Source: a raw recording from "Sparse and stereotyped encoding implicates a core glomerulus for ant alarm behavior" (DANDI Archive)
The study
The authors image odour-evoked calcium responses in the antennal lobe, the brain's first smell centre, of living clonal raider ants (Ooceraea biroi), asking how alarm pheromones are represented across glomeruli and how alike this is between individuals.

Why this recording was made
It is one of many in which an alarm pheromone, a general odorant or paraffin oil (negative control) was given; nobody chose it for what it shows, and it may be uneventful. Here a female worker, 98-104 days into adulthood, received 0.75% 4-methyl-3-heptanol, an alarm pheromone, from 2.3 to 7.3 s. Olfactory sensory neurons express GCaMP6s (ObirOrco-QF2, 15xQUAS-GCaMP6s), brighter when calcium rises. Right antennal lobe; up is lateral, right anterior, though the picture may be rotated or mirrored. Two-photon maximum projection of 8 of 33 planes (35-140 µm deep), so depth is lost; 40 volumes about 1.2 s apart, 0-47.18 s; 0.385 µm per pixel. Left: fluorescence, dim planes brightened. Right: largest dF/F among planes against the first two volumes, black 0% or less, white +150%; falls are not shown. Sideways shifts were corrected per plane; movement or depth drift can still cause speckle, patches or bright edges. Bleaching is uncorrected.

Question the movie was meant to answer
Does fluorescence in the antennal lobe change around the odour pulse, and if so where, when and for how long?

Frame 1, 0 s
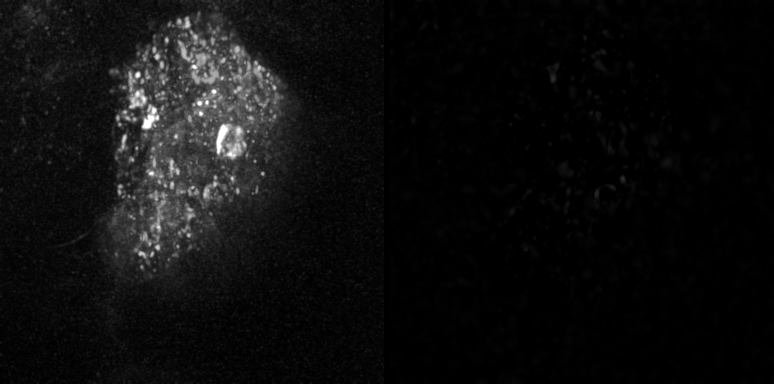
The antennal lobe is at rest, about two seconds before the alarm pheromone arrives. Olfactory sensory neurons in the antenna send their axons here, where they end in glomeruli, the compact knots of synapses with projection neurons and local interneurons. In insects generally, neurons sharing a receptor converge on the same glomerulus, and clonal raider ants have roughly 500. When an odorant opens a receptor-Orco channel, the neuron depolarises and fires, and calcium enters its terminals. GCaMP6s is in the sensory neurons, so it reports this input rather than the output of the lobe.

Resting fluorescence fills the lobe but is uneven: one compact, glomerulus-sized body with a bright rim stands out, and many bright puncta are scattered through the neuropil. These probably reflect dense reporter or terminals, perhaps some autofluorescent granules; brightness alone does not show activity. The dF/F map is almost empty, as it must be since this volume forms half the baseline, and its faint arcs fit slight tissue movement better than firing.

The pulse of 4-methyl-3-heptanol will test whether a few glomeruli or many receive calcium-raising input, and how long it outlasts the odour.

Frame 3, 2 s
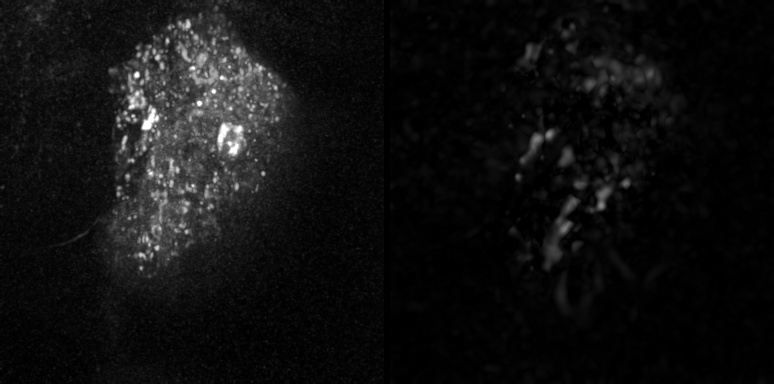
The alarm pheromone has only just been switched on, and the lobe shows modest scattered increases that cannot yet be called an odour response. By volume timing this scan begins about 0.1 s after valve opening, though its planes were collected over the following second or so. Sensory neurons can fire within a fraction of a second of odour contact, so early calcium entry into their terminals is possible.

The dF/F map was nearly empty one volume earlier. Now it has elongated patches along one lobe edge and through the neuropil beyond the bright body, plus a weaker, diffuse group elsewhere. Tissue movement probably explains much of this: the bright body looks different in outline, a rounded profile near it has faded, the thin fibre outside the lobe has shifted, and faint arcs extend past the dense neuropil. Real glomerular input should keep its place and strengthen during the pulse.

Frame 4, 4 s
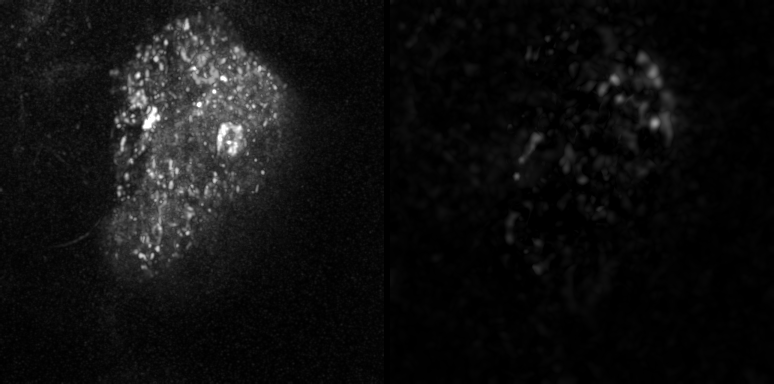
The lobe is now more than a second into the alarm-pheromone pulse, and its sensory terminals show one small local rise rather than a strong response across glomeruli. The elongated patches in the neuropil beyond the bright body have largely faded, and the stripe along the far lobe edge has weakened, which supports the earlier reading that they came from tissue movement.

The best candidate for real input is on the lobe flank beside the bright body. There a compact spot at the margin, under 4 µm across, has about doubled its fluorescence within one volume, and a smooth haze beside it, roughly 5 by 8 µm, has brightened by about a fifth. The puncta around them keep their arrangement, so a depth shift does not easily explain the pair. They could be part of one weakly activated glomerulus, although a single volume cannot yet show whether the rise is sustained, and a bright punctum moving into the plane could look similar. Several fainter spots lie nearby. The bright body itself shows no appreciable rise, so its high resting fluorescence gives no sign of odour tuning so far.

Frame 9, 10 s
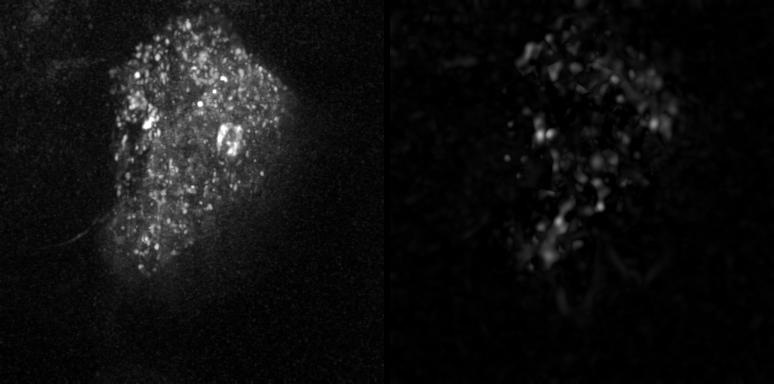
Calcium has probably risen in a small part of the lobe flank, but the lobe as a whole never mounted a strong response during the pulse, which ended at 7.3 s. The compact spot at the flank margin stays in place, peaks at 6 s at about 110% above rest and is still about 75% above it now, more than 2 s after odour-off. The haze beside it holds a steady rise of about 16-23% from 4 s to now. That persistence fits sustained input to part of one glomerulus better than the fleeting patches do. The spot's small dip at 5 s and its peak at 6 s coincide with changes in the neighbouring puncta, so depth shifts probably modulate it and could still be the cause.

The broader increase now, across the neuropil and toward the narrow end of the lobe, is probably mostly movement. It arrives after the pulse, while the bright body and the irregular cluster across the lobe have changed outline and the thin fibre outside is clearer. A bright spot beside that cluster since 8 s is equally doubtful, because elongated patches flickered there at 2 and 5 s. Delayed sensory firing remains possible, but would need to persist in fixed glomeruli.

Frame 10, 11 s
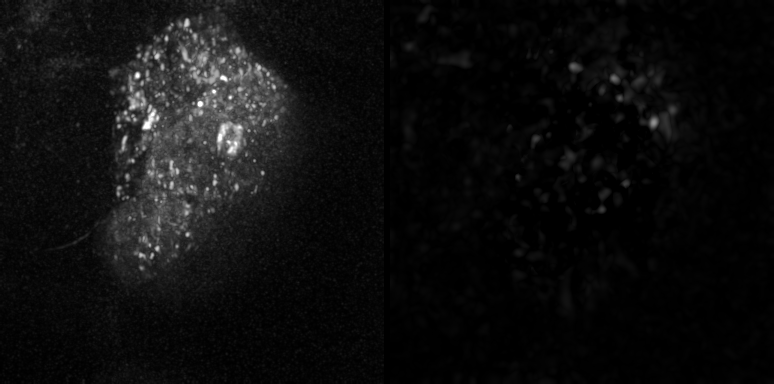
The widespread rise across the lobe has collapsed within one volume, so it was probably tissue movement rather than delayed sensory firing. Firing that declined together in so many terminals could give a similar fall, but GCaMP6s releases calcium slowly and usually leaves a graded tail. Here the signals near the irregular cluster and at the narrow end drop almost to baseline, while the narrow end itself changes from dense puncta to a smoother, hazier texture, as though another depth were being sampled. The spot beside the cluster, prominent since 8 s, has nearly gone too, which supports the doubt about it.

The flank-margin spot is unmoved by this collapse: it keeps almost the same brightness more than 3 s after odour-off, along with two weaker spots farther along the same flank. Outlasting the collapse makes a small, lingering calcium signal there more credible. The haze beside it has fallen to about half its earlier rise, which could be calcium clearing or a change of depth. The bright body shows no rise and is about 16% dimmer than at rest, another sign that the sampled depth is changing, with some bleaching possible.

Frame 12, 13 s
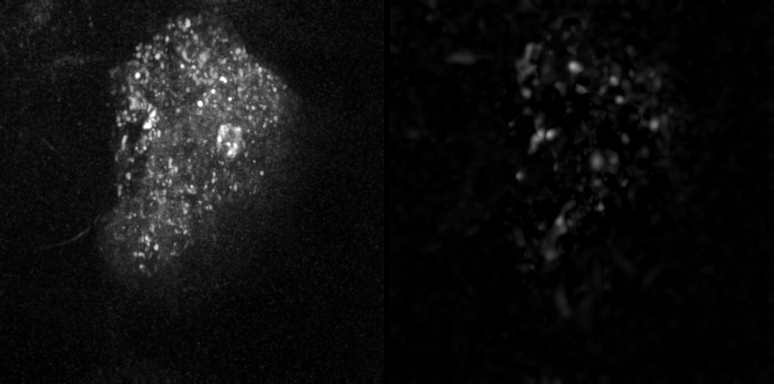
The sensory terminals still give no lobe-wide odour response. The scattered rise that collapsed at 11 s has returned across the lobe, about 6 s after odour-off. Calcium from a finished pulse should decay, not vanish in one volume and rebound over the next two. The rebound coincides with the narrow end regaining its dense puncta and the irregular cluster changing outline, and it includes an elongated streak in the narrow end. The tissue is therefore probably shifting back and forth in depth.

The flank-margin spot does not follow that rebound. It steps down to about half its 6 s peak and then holds, while the farther flank spots hold or strengthen slightly. A slow decline that ignores the lobe-wide swings fits lingering calcium better than the same back-and-forth movement, although a slow drift in depth could also dim it.

Two smooth, rounded patches beside the bright body, barely hinted at earlier, hold their place for two volumes. They look more like small glomeruli than edges do, so late or spontaneous firing is possible, but they appeared along with the suspected movement.

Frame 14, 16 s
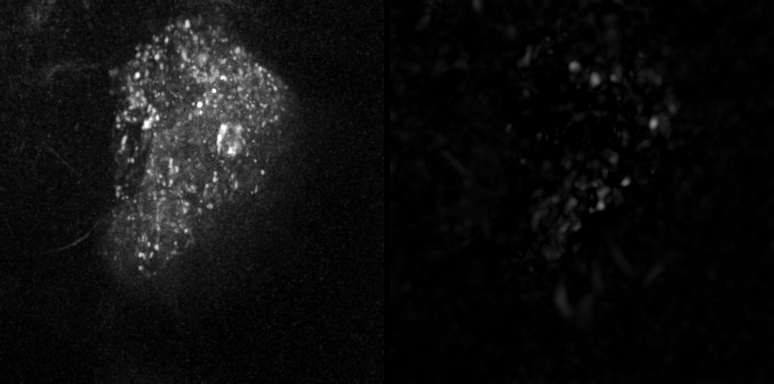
The sensory terminals show no coordinated response more than 8 s after the alarm pheromone ended; scattered signals keep changing place instead. The larger of the two rounded patches beside the bright body fades strongly within one volume and does not recover. Brief spontaneous firing remains possible, but GCaMP6s usually decays more gradually, so movement is the likelier cause. Signal beside the irregular cluster also disappears, while a mottled rise emerges between the bright body and narrow end. Faint arcs outside the dense neuropil, clear at 13 s and weaker at 15 s, strengthen again in almost the same place, as if the tissue is moving back and forth between positions.

The flank-margin spot stays in place and regains only a little brightness, still well below its 6 s peak. Small changes in depth could add such a wobble to a slowly falling calcium signal, or the whole spot could be a displaced punctum. Another compact spot, at the broad end, persists across these volumes, so a small area of ongoing terminal activity is possible there, though a lasting offset fits as well. The bright body still shows no rise and remains dimmer than at rest.

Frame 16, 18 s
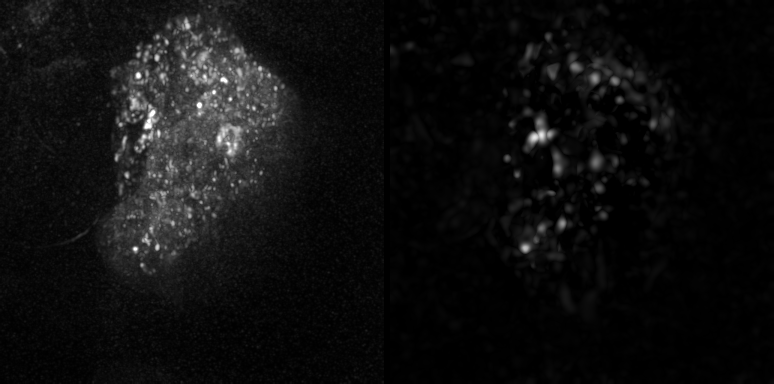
The sensory terminals' widest strong increase so far appears almost 11 s after the alarm pheromone ended, but it probably reflects the lobe moving to another depth rather than delayed firing. Beside the irregular cluster, the spot seen between 8 and 15 s returns in the same place at 17 s and becomes a brighter, lobed group at 18 s. A two-step build-up could come from spontaneous calcium entry, yet the spot had gone altogether at 16 s and the cluster itself takes on a different outline in the same volumes. The bright body also looks more broken up, and the narrow end loses its mottled rise while a different set of puncta appears there, one of them matching a bright granule. Calcium alone would not rearrange anatomy like this.

The flank-margin spot dims over these volumes but keeps its place. This continues a slow, uneven decline from its 6 s peak, which leaves lingering calcium possible, while the extra drop at 18 s suggests that tissue position also affects it. The broad-end spots hold their places and gain neighbours, so weak ongoing activity there is possible, though a lasting displacement would look similar.

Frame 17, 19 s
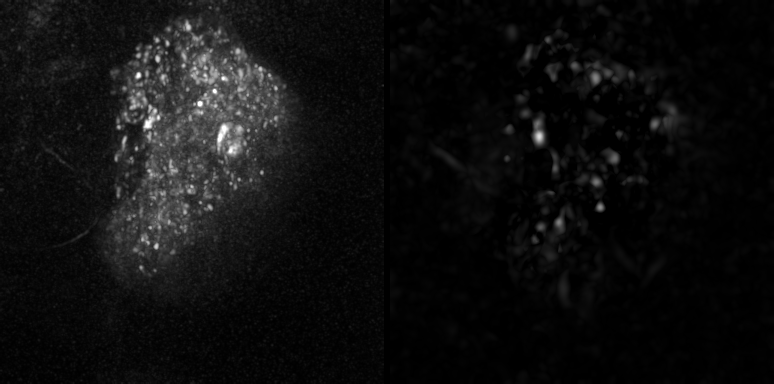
The lobe appears to shift in depth again, and the terminals' strongest late rise breaks apart within one volume. Beside the irregular cluster, the side lobes of the group vanish while its centre stays bright. Calcium clearing from one glomerulus should fade more evenly and gradually, although separate terminals in the group could differ.

Structures that should not depend on odour change at the same time. A second thin fibre outside the lobe, barely visible at 18 s, sharpens and leaves a matching streak in dF/F. The bright granule at the narrow end disappears together with its dF/F spot, which supports the earlier reading that this spot was a displaced granule. The bright body regains a compact, bright-rimmed outline without a clear rise over baseline.

The flank-margin spot recovers only slightly, to less than half of its 6 s peak, so its slow fade continues with small wobbles as the tissue moves. The haze beside it also brightens again in this volume, 12 s after odour-off, which fits displacement better than calcium. One broad-end spot holds its place while its neighbours weaken, leaving only slight room for local ongoing activity.

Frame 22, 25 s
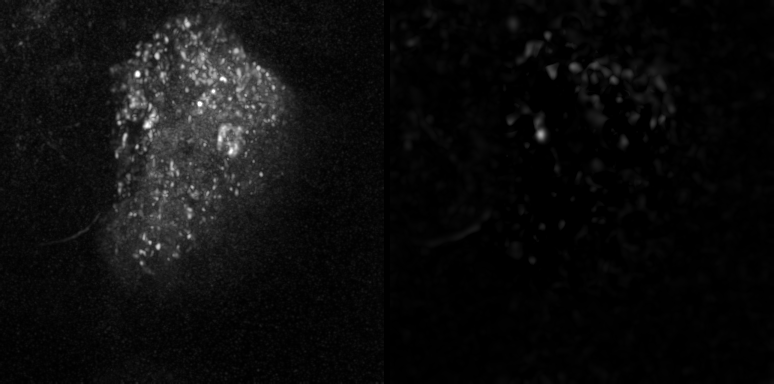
The sensory terminals still show no lobe-wide odour response about 18 s after the pulse, and the late rises subside across most of the lobe. A broad rise at 21 s again includes two rounded patches beside the bright body, resembling those at 13 s, but both have faded strongly one volume later. Recurrent spontaneous firing could use the same glomeruli, yet GCaMP6s should not clear so fast, so the tissue is probably revisiting a similar depth.

The spot beside the irregular cluster makes the same point: it almost vanishes at 22 s, returns in place at 23 s, then stays bright as its surroundings dim. Resting fluorescence now drops too, unevenly: in the last volume the narrow end loses about a tenth of its light and the cluster region nearly as much, while the flank does not change. Bleaching alone should not be so sudden or so local, so this also points to a depth shift. Signal outside the lobe moves from one thin fibre to the other.

The flank-margin spot continues its slow fade and is now weak. Several broad-end spots persist throughout, even at 22 s, so weak ongoing terminal activity remains possible there, though a lasting offset fits as well.

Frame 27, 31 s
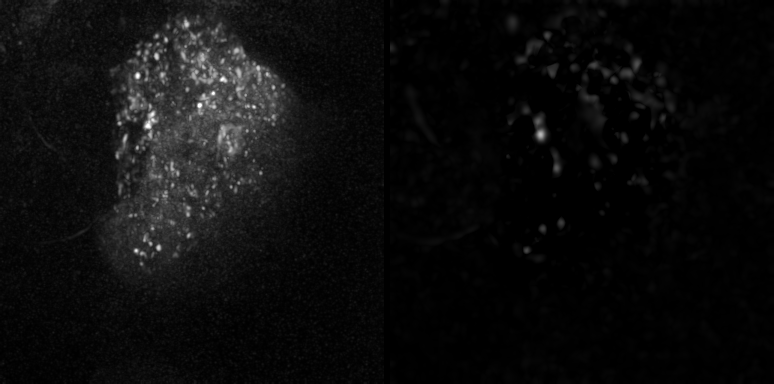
The sensory terminals remain without a lobe-wide odour response some 19-24 s after the pulse, and the lobe still seems to be moving in depth. At 27 s the spot beside the irregular cluster dims sharply while elongated signals run along the lower flank toward the narrow end. Curved streaks appear beyond that end, outside the dense neuropil. The flank signals are gone one volume later, too fast for ordinary GCaMP6s clearance, and the outside streaks are hard to explain by calcium in glomerular terminals.

The cluster spot returns in place at 28 s and stays bright through 31 s, making it the steadiest signal here. Sustained spontaneous input to one glomerulus could do this, but its abrupt dropout and an elongated neighbour that waxes and wanes favour displaced bright tissue. By 31 s the bright body has lost much of its crisp rim and is about 40% dimmer than at rest, compared with about a quarter for the lobe as a whole, and dF/F has shifted toward the second outside fibre, as expected if a different depth is sampled. Broad-end spots persist but vary in strength, so they remain ambiguous.

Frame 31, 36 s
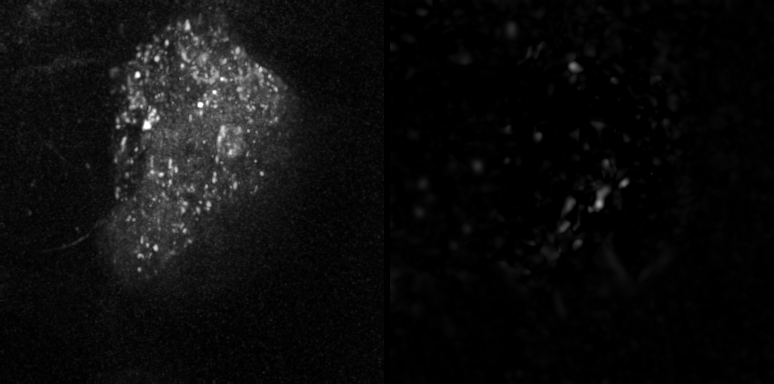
The sensory terminals still show no odour-locked activity almost 29 s after the pulse; instead the lobe appears to shift abruptly, partly as it did at 27 s. From 31 to 35 s the spot beside the irregular cluster and its elongated neighbour hold their places and brighten, while many other sites rise with them. That slow growth alone could be spontaneous calcium entry, but at 36 s nearly all of it collapses within one volume. Total fluorescence does not fall with it and even rises slightly, so the terminals have not simply lost calcium; different tissue is being sampled.

Elongated signals appear along the lower flank in that same volume, resembling those at 27 s. The resting puncta across the lobe do not match 27 s especially well, however, so this looks like a similar movement rather than a return to the same position. The bright body regains part of its rim and the cluster becomes more compact. Angled streaks outside the lobe, present since 34 s, also point to moving tissue. One broad-end spot, brightest at 34 s, survives the switch, leaving only weak, local terminal activity possible there.

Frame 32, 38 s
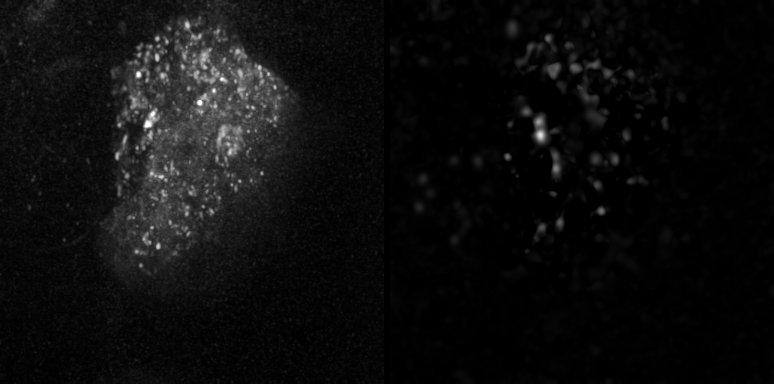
The sensory terminals still show no odour-locked activity about 30 s after the pulse, and the lobe has probably moved back out of the position it reached at 36 s. Within one volume, the spot beside the irregular cluster and its elongated neighbour return in their old places, while the lower-flank signals largely vanish. A fast rise alone could be a burst of calcium entry, since GCaMP6s brightens faster than it dims. However, the thin fibre outside the lobe almost disappears and the cluster becomes longer and more broken up in the same volume, as expected if different tissue is being sampled.

Two rounded patches beside the bright body also reappear, resembling those at 13 and 21 s. Repeated firing in the same small glomeruli remains possible, but they again accompany a lobe-wide rebound. The broad-end spot stays in place, though dimmer, as neighbours brighten around it, so any ongoing terminal activity there remains unproven.

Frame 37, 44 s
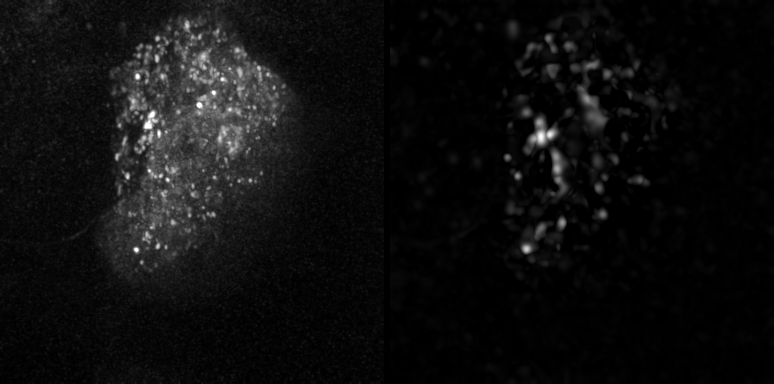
The sensory terminals show their widest late rise about 36 s after the alarm pheromone ended, but the lobe has probably moved near a depth it visited at 18 s rather than responded. The spot beside the irregular cluster again becomes a lobed group, and a bright granule reappears at the narrow end with a matching dF/F spot, much as before, and the resting puncta across the lobe resemble those at 18 s more than such a long gap would predict. The bright body remains blurred and dim, and the thin fibre outside the lobe sharpens.

The path there was not steady. Elongated lower-flank signals came and went within one volume at 39 s, leaving a compact spot in place, and most sites dimmed by 41 s before rebounding. The cluster spot stayed visible throughout, while its elongated neighbour nearly vanished and then returned.

A smooth patch between the bright body and broad end strengthens in place from 41 to 44 s. Spontaneous calcium entry into a glomerulus could look like this, but it rises with the rest of the lobe, so displacement remains likelier.

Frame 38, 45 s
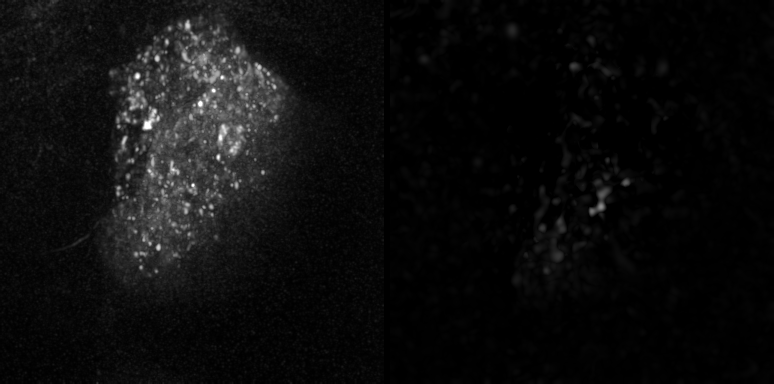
The sensory terminals lose nearly all of the late rise in about one second, about 37 s after the alarm pheromone ended, so the lobe has probably moved to another depth again. GCaMP6s should leave a graded tail as calcium clears, but the lobed group beside the irregular cluster disappears and its elongated neighbour is barely visible. Total fluorescence does not fall, and the middle of the lobe brightens, which also argues against calcium loss. The smooth patch between the bright body and broad end goes with them; having built up over several volumes, it was the better candidate for spontaneous input, but this fall favours displacement.

The resting structures change too, and across the lobe they change in much the same way as at 36 s: the cluster becomes more compact, the bright body regains sharper puncta along its rim, and the bright granule at the narrow end is lost along with its dF/F spot. A small group now brightens on the lower flank, broadly as at 27 and 36 s. Among the broad-end spots, one remains in place but weak, leaving little support for ongoing activity there.

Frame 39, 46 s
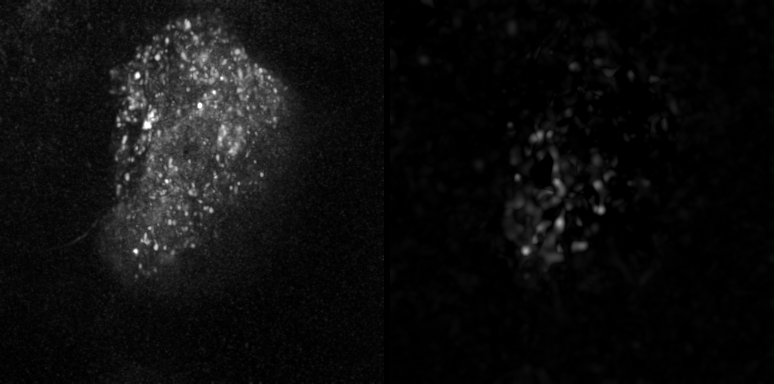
The sensory terminals show another scattered rise almost 39 s after the alarm pheromone ended, and the lobe has probably shifted yet again. The spot beside the irregular cluster returns, and the bright granule at the narrow end reappears with its dF/F spot, as at 18 and 44 s. The rest of the resting puncta resemble 44 s poorly, though, and the smooth patch near the bright body does not come back, so the lobe has reached a new position or tilt rather than the one it just left. The bright body again blurs and loses its sharp rim puncta. A new chain of elongated signals runs from the cluster toward the narrow end, and the lower-flank group splits into separate spots. A burst of calcium entry can brighten GCaMP6s this fast, but would not bring back a granule or blur resting anatomy.

The broad end stays nearly silent, so its earlier persistent spots gain no support as active terminals. With the recording almost over, only the small flank-margin rise began with the pulse in these planes. Weak input hidden by the movement, or input to glomeruli in the 25 planes not shown, remains possible.

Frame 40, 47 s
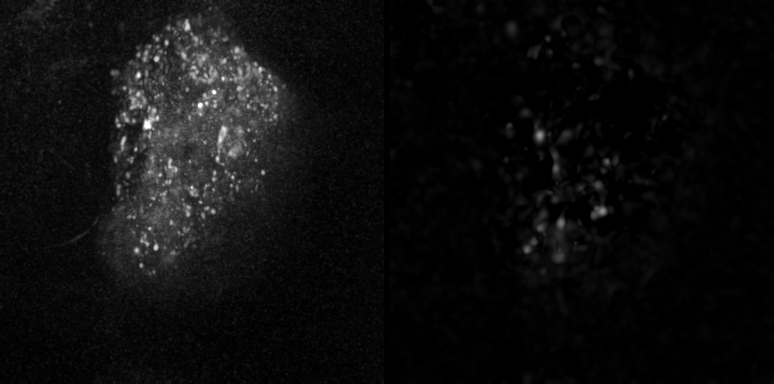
The sensory terminals end the recording without a lobe-wide odour response, almost 40 s after the alarm pheromone ended, and the lobe has probably shifted once more. The side lobes of the spot beside the irregular cluster weaken while its centre stays bright, the narrow-end granule dims together with its dF/F spot, the bright body regains part of its rim, and the outside fibre lengthens. These details recall 18 to 19 s, but the lobe's puncta as a whole do not move in the same way. Parts of the elongated chain hold their places, but its curved middle is lost.

The lower-flank group also stays bright and gains a neighbour. It has sometimes replaced the cluster spot, as at 36 and 45 s, and sometimes shared the lobe with it, as at 19 and 39 s. That variety suggests several tissue positions rather than two, or spontaneous calcium entry in one of them.

Fluorescence therefore does change, mostly in shifting places long after the pulse. The small flank-margin rise is the exception in timing, but it alone cannot establish a response to 4-methyl-3-heptanol. Input masked by movement, or confined to unshown planes, cannot be excluded, so this is not proof that the ant failed to detect it.

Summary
Olfactory sensory neurons send axons from the antenna into the antennal lobe and end in glomeruli. When an odorant opens receptor-Orco channels, they fire, calcium enters their terminals and GCaMP6s brightens, so this recording reports input to the lobe. At rest (0 s), reporter filled the lobe unevenly, with one bright-rimmed body and many puncta. During the pulse (2.3-7.3 s) only one small place on the lobe flank changed in time with it: a compact spot appeared at 4 s, peaked near +110% at 6 s and faded almost smoothly, with a time constant of about 13 s, until about 33 s. A haze beside it rose by about a fifth from 4 to 10 s. Larger scattered rises came at 10, 13, 18, 21, 31-35, 38, 44 and 46 s. Several collapsed within one volume (11, 36, 45 s); at 36 and 45 s total fluorescence did not fall, while puncta, the bright body and fibres outside the lobe changed. The lobe therefore probably moved repeatedly among several depths. Overall fluorescence also sank unevenly, by about a quarter at its lowest, from depth drift and probably bleaching.

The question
Partly answered. Fluorescence changes, but no strong response to the pheromone is shown in these planes. The flank-margin spot is the best candidate: it began about a second into the pulse while neighbouring puncta stayed put, and its fade ignored most lobe-wide swings. It is not proof. The baseline ended just as the pulse began, another recording of the same odour in this ant shows no matching spot, and an ant given only paraffin oil shows one with nearly the same course, so the air puff, the solvent or a small displacement could explain it. Honey bee antennal lobes do respond to clean air (PMC8691435). The larger, later increases, beside the irregular cluster, at the narrow end and along the lower flank, follow tissue position. By contrast, 12% 4-methyl-3-hexanol in this ant lit a patch about 11 µm across from 7-8 s that faded over some 20 s, so its terminals can respond, with a delay. The corresponding site stays weak here. Input masked by movement or in the 25 unshown planes remains possible, so insensitivity is not shown.

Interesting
1. One glomerulus-sized body is far brighter at rest than its surroundings, with no rise during odour. It recurs in other recordings of this ant and here dims by about 40%, more than the lobe. It could be a glomerulus with dense reporter or high resting calcium, or a non-glomerular structure; the dimming could be depth drift or bleaching. Synapsin staining, a calcium-insensitive marker and a wider odour panel would separate these.

2. The lobe seems to revisit a similar position at 18 and 44 s, and to make a similar jump at 36 and 45 s. Muscle or gut contractions might move the brain, perhaps more in an aroused ant; slow preparation drift could contribute. I am fairly confident of movement, but its cause is a guess, and the paraffin-oil recording also shows large late changes, so no odour link is supported. Faster imaging with a red structural marker and muscle recording would test this.

3. The flank-margin spot fades far more slowly than GCaMP6s after single spikes in mouse sensory neurons (time constant about 0.7 s, PMC5898788). If it is calcium, firing must outlast the odour, perhaps because odorant lingers; if not, it is a drifting punctum. Repeated odour and oil puffs with a longer baseline would decide.

